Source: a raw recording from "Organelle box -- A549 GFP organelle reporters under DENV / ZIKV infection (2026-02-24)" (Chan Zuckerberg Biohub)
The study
Live human A549 lung adenocarcinoma cells, each well carrying one GFP-tagged organelle marker (MAP4, TOMM70, VPS35, ATG101, RAB11A or PEX3), were imaged in 3D every 6 h on a spinning-disk confocal in two uninfected wells, a Dengue-infected well and a Zika-infected well.

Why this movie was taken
It is one of 9 fields from the Zika well (D2) with the TOMM70 marker, part of a collection for comparing organelles across conditions; it was not chosen for what it shows. Left panel: GFP-TOMM70 (mitochondrial outer membrane), maximum projection that may not span the cells' whole depth, gamma 0.7, brightest parts can saturate. Right panel: label-free phase of the same field, one plane, reconstructed from brightfield. No channel reports which cells are infected; virus dose is not given. Four frames, at 0, 6, 12 and 18 h after the first; filming began a few hours after virus was added, so 0 h is not the time of infection. 0.352 µm per pixel at source; fluorescence is reduced in size. No bleaching, drift or focus correction was added. Cells can move, divide or detach unseen between frames. Fields of one well may overlap and are not independent replicates.

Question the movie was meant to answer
Do the mitochondrial signal, cell shape or cell number change over 18 h in a Zika-exposed culture, and would any change differ from uninfected or Dengue wells?

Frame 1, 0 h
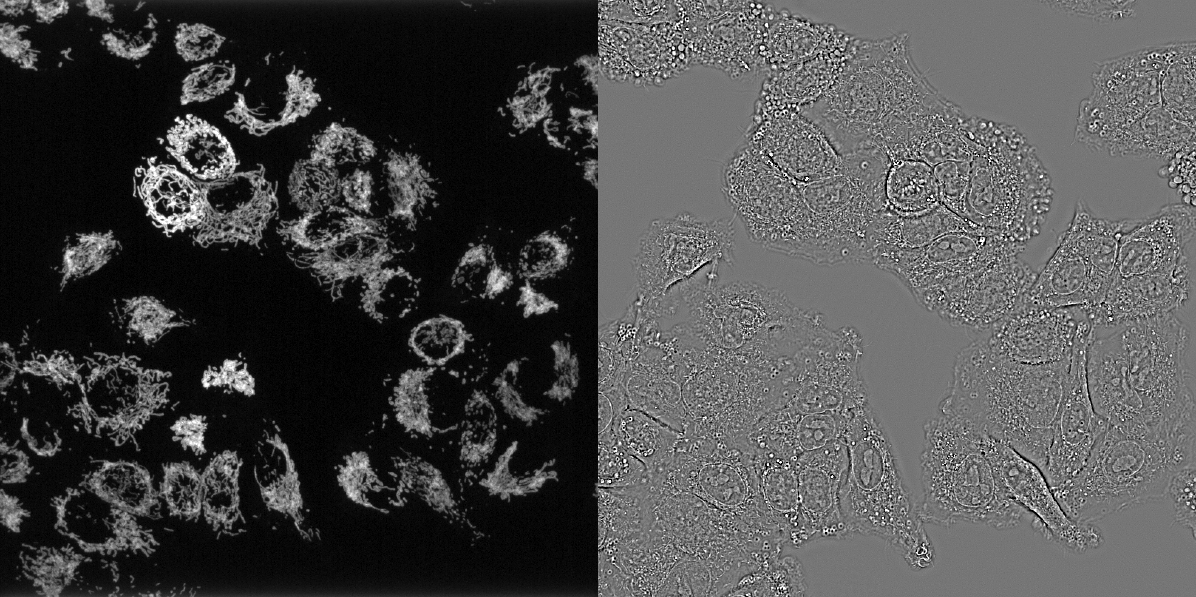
These A549 lung epithelial cells grow as flat, adherent islands, and GFP-TOMM70 marks the mitochondrial outer membrane, where TOMM70 receives proteins for import. From other work, TOMM70 also helps relay antiviral signals from MAVS. Mitochondria constantly fuse, divide and move on microtubules, so network shape reflects that balance. Zika replicates on ER membranes that contact mitochondria, and other studies report elongation or fragmentation depending on cell type. The movie asks whether networks, cell shape or cell number shift as exposure continues.

At this point most cells keep well-spread bodies, visible nuclei and cell-cell contacts, with open substrate between islands. Many networks are tubular and surround the nucleus, but the cells already differ. Of two strongly labelled neighbours, one holds long, looping tubules and the other mostly short, thick pieces around its nucleus; their brightness may simply reflect more tagged protein. Other cells gather mitochondria into a crescent on one side of the nucleus, and a few hold compact clumps. One rounded cell in the upper island has finely dispersed mitochondria and may be entering division. Vesicles or blebs crowd some island margins, a possible sign of stress. Because virus was already present, this is not an uninfected baseline, and none of these differences identifies an infected cell.

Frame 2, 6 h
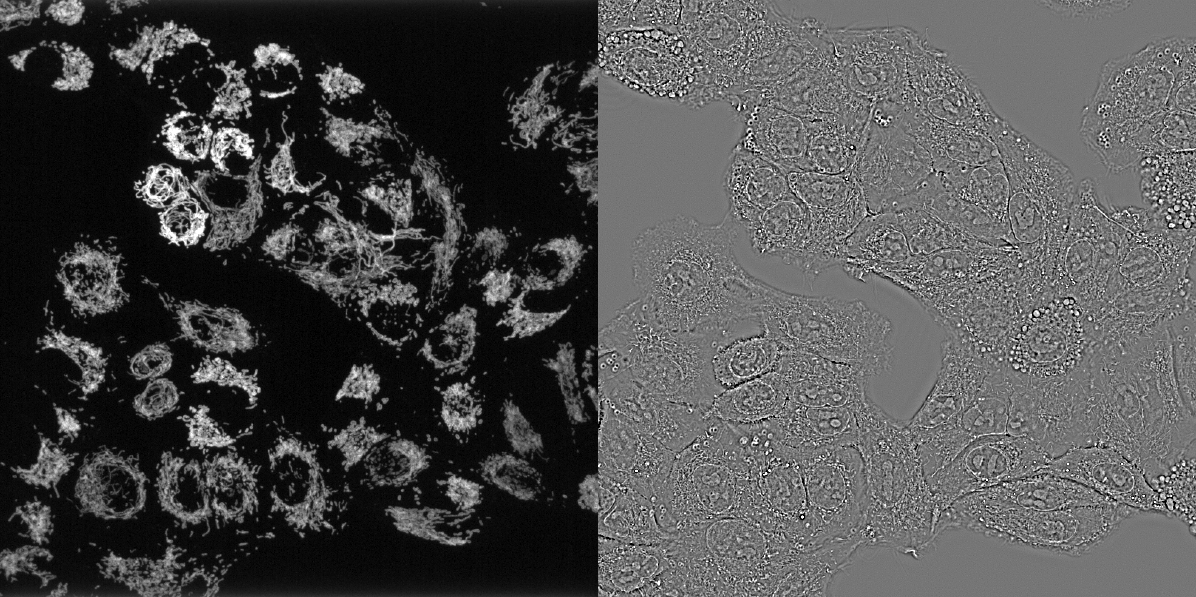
The culture is still proliferating and spreading, with no field-wide mitochondrial collapse. Each of the two strongly labelled neighbours has been replaced by a pair of smaller cells, almost certainly daughters of divisions completed between frames. Each pair keeps its parent's brightness and roughly its network style: long looping tubules in one, shorter, thicker pieces in the other. Mitochondria usually fragment in mitosis and refuse afterwards, so both families have rebuilt a parent-like network within 6 h. That fits inherited tagged-protein level and fusion-fission balance, but an infection would be inherited too, so the likeness neither supports nor weakens a viral cause. Their dimmer neighbour stays undivided and tubular. The rounded cell of the upper island has gone, as expected if it divided, though its daughters cannot be picked out. Two small, adjacent cells with ring-shaped networks in the lower island may also be recent sisters.

Cells have spread from about 74% to 81% of the field, narrowing the gap between islands, and some along the upper island's edge have stretched, with mitochondria aligned lengthwise. A few cells now carry dense vesicles around the nucleus, possibly lipid droplets or vacuoles. Infection could contribute, but vesicles were already present at 0 h.

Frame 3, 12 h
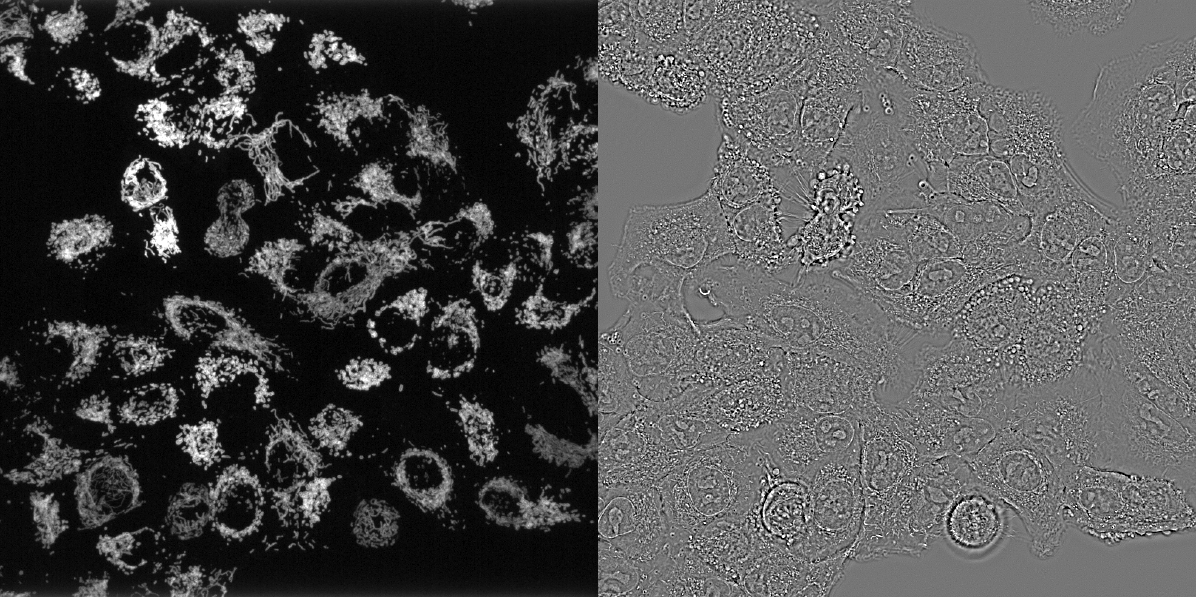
The culture keeps dividing while its mitochondria diverge from cell to cell. Where the dim, undivided neighbour lay at 6 h, a contracted dumbbell-shaped cell, probably that one, holds fine mitochondria in both lobes and through its waist. This fits cytokinesis, with mitochondria being shared between daughters; its rough, blebbed surface and retraction fibres can accompany division, but early death is not excluded. Two more cells of the lower island have rounded. One at the free margin has short mitochondria dispersed throughout and is probably in mitosis. The other, one of two tubular neighbours at 6 h, holds dim, fine mitochondria on both sides of a clear central band, which may be the space occupied by chromosomes or spindle.

Network style has not held within the bright families: the upper pair has broken into shorter pieces, while one of the lower pair keeps a tubular ring and the other a compact tangle. Short, separate mitochondria are commoner elsewhere too, with about an eighth more free ends per length of network than at 0 h, and one vesicle-rich cell has swollen, bead-like ones, suggesting more fission or stress. Zika, crowding or metabolic change could contribute. Long tubules persist in other cells, so the response is not uniform, and spreading cells have largely closed the gap between islands.

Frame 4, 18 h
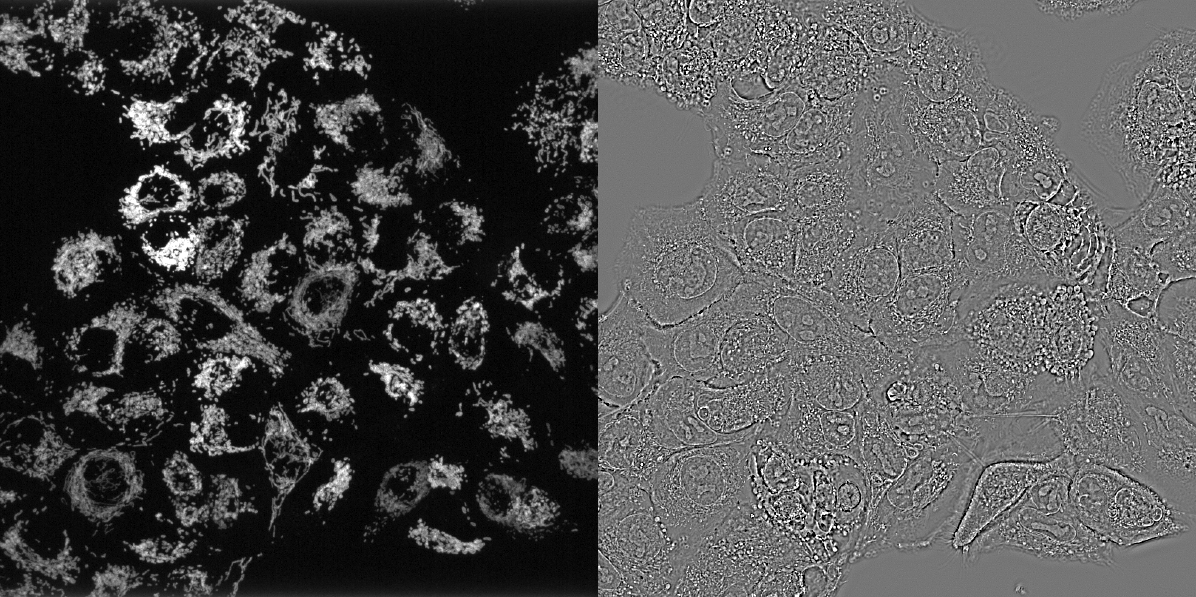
The dumbbell-shaped cell was dividing, not dying: two equally dim, flattened daughters with clear nuclei now lie beside the bright pair, their short-to-tubular mitochondria spread around each nucleus. The rounded cell at the lower free margin has gone; a thick-edged, angular cell with dim mitochondria lies nearby, but no daughter pair can be assigned, so its division is only presumed. Where the other rounded cell and its neighbour lay, the lower island holds a crowded group of small, refractile profiles, at least three ringed by short mitochondria. These could be new daughters packed against a shrinking neighbour, or cells becoming vacuolated.

Fragmentation has advanced in some cells. The long-tubule cell near the bright pair now holds shorter, thicker, bent pieces, and a well-spread cell in the island across the gap has exchanged tubules for scattered fragments as its body became more granular. The lower bright cell has packed short mitochondria to one side of its nucleus. A cell at the upper island's edge is thrown into concentric ridges, probably by contraction, and spreading has stalled, with cells still covering about 88% of the field. This could reflect stress from Zika, crowding or nutrient depletion. Other cells keep dense filamentous rings, and TOMM70 signal is not broadly lost, so the response remains patchy.

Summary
These A549 cells remodel their mitochondria by fusion and fission, and share them between daughters at division. GFP-TOMM70 shows the outer membrane of that network. At 0 h most cells were well spread, with tubular networks or clusters of mitochondria beside the nucleus, and they already differed from one another. By 6 h two strongly labelled cells had each become a probable daughter pair that still resembled its parent, while cells spread toward the neighbouring island. By 12 h the gap between islands had largely closed, the upper pair had fragmented, the lower pair had diverged, and their dim neighbour was probably in cytokinesis, while two other cells had rounded. By 18 h the dim cell had left two flattened daughters with partly tubular networks, one edge cell had become ridged, and a crowded refractile group had formed in the lower island. Short mitochondria became steadily commoner, yet some cells kept dense filamentous rings. TOMM70 signal did not collapse. Fission, reduced fusion, infection or crowding could explain the patchy shift.

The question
Partly. In this Zika-exposed field, free mitochondrial ends per length of network rise by about a fifth over 18 h, while TOMM70 brightness within labelled areas stays within about 5%. Cell cover grows from about 74% to 88%, and a rough count by eye rises from about 50 to about 70 nuclei, with divisions and perhaps immigration contributing. Measured the same way, one other Zika field and one Dengue field also gain about a fifth to a quarter more ends, whereas three fields from the two uninfected wells gain a tenth or less, even one that reached about 90% cover. That makes crowding alone less likely and hints at a change in the virus-exposed wells, but not one specific to Zika. Vesicle-rich cells also occur without virus. With one well per virus, few fields and no infection marker, this is a lead, not proof; replicate wells, viral-antigen staining and blinded scoring are needed.

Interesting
1. Sister cells diverge. The lower bright pair looked alike at 6 h, but by 12 h one held a ring and the other a compact tangle. Unequal inheritance, stress or local crowding could separate them. The divergence is fairly clear, its cause unknown. Imaging every few minutes with a Zika reporter would test this.

2. Coarse, refractile profiles fill part of the lower island at 18 h, where a rounded cell lay at 12 h. Short mitochondria ring at least three, so some are probably small cells or nuclei, not vacuoles. Zika can cause ER-derived vacuolation and paraptosis-like death (PMC6971992), and infected A549 cultures begin to round about 24 h after infection in one study (PMC9431523). Daughters crowded together are the alternative; confidence is low. Membrane, ER and viral-envelope staining would distinguish them.

3. A lower-island cell keeps a dense filamentous ring from 6 to 18 h, apparently undivided, while others fragment. It may be uninfected, resistant or in cell-cycle arrest. That it is the same cell is likely; the explanation is a guess. Tracking with a cell-cycle reporter, then staining for viral antigen, would test it.

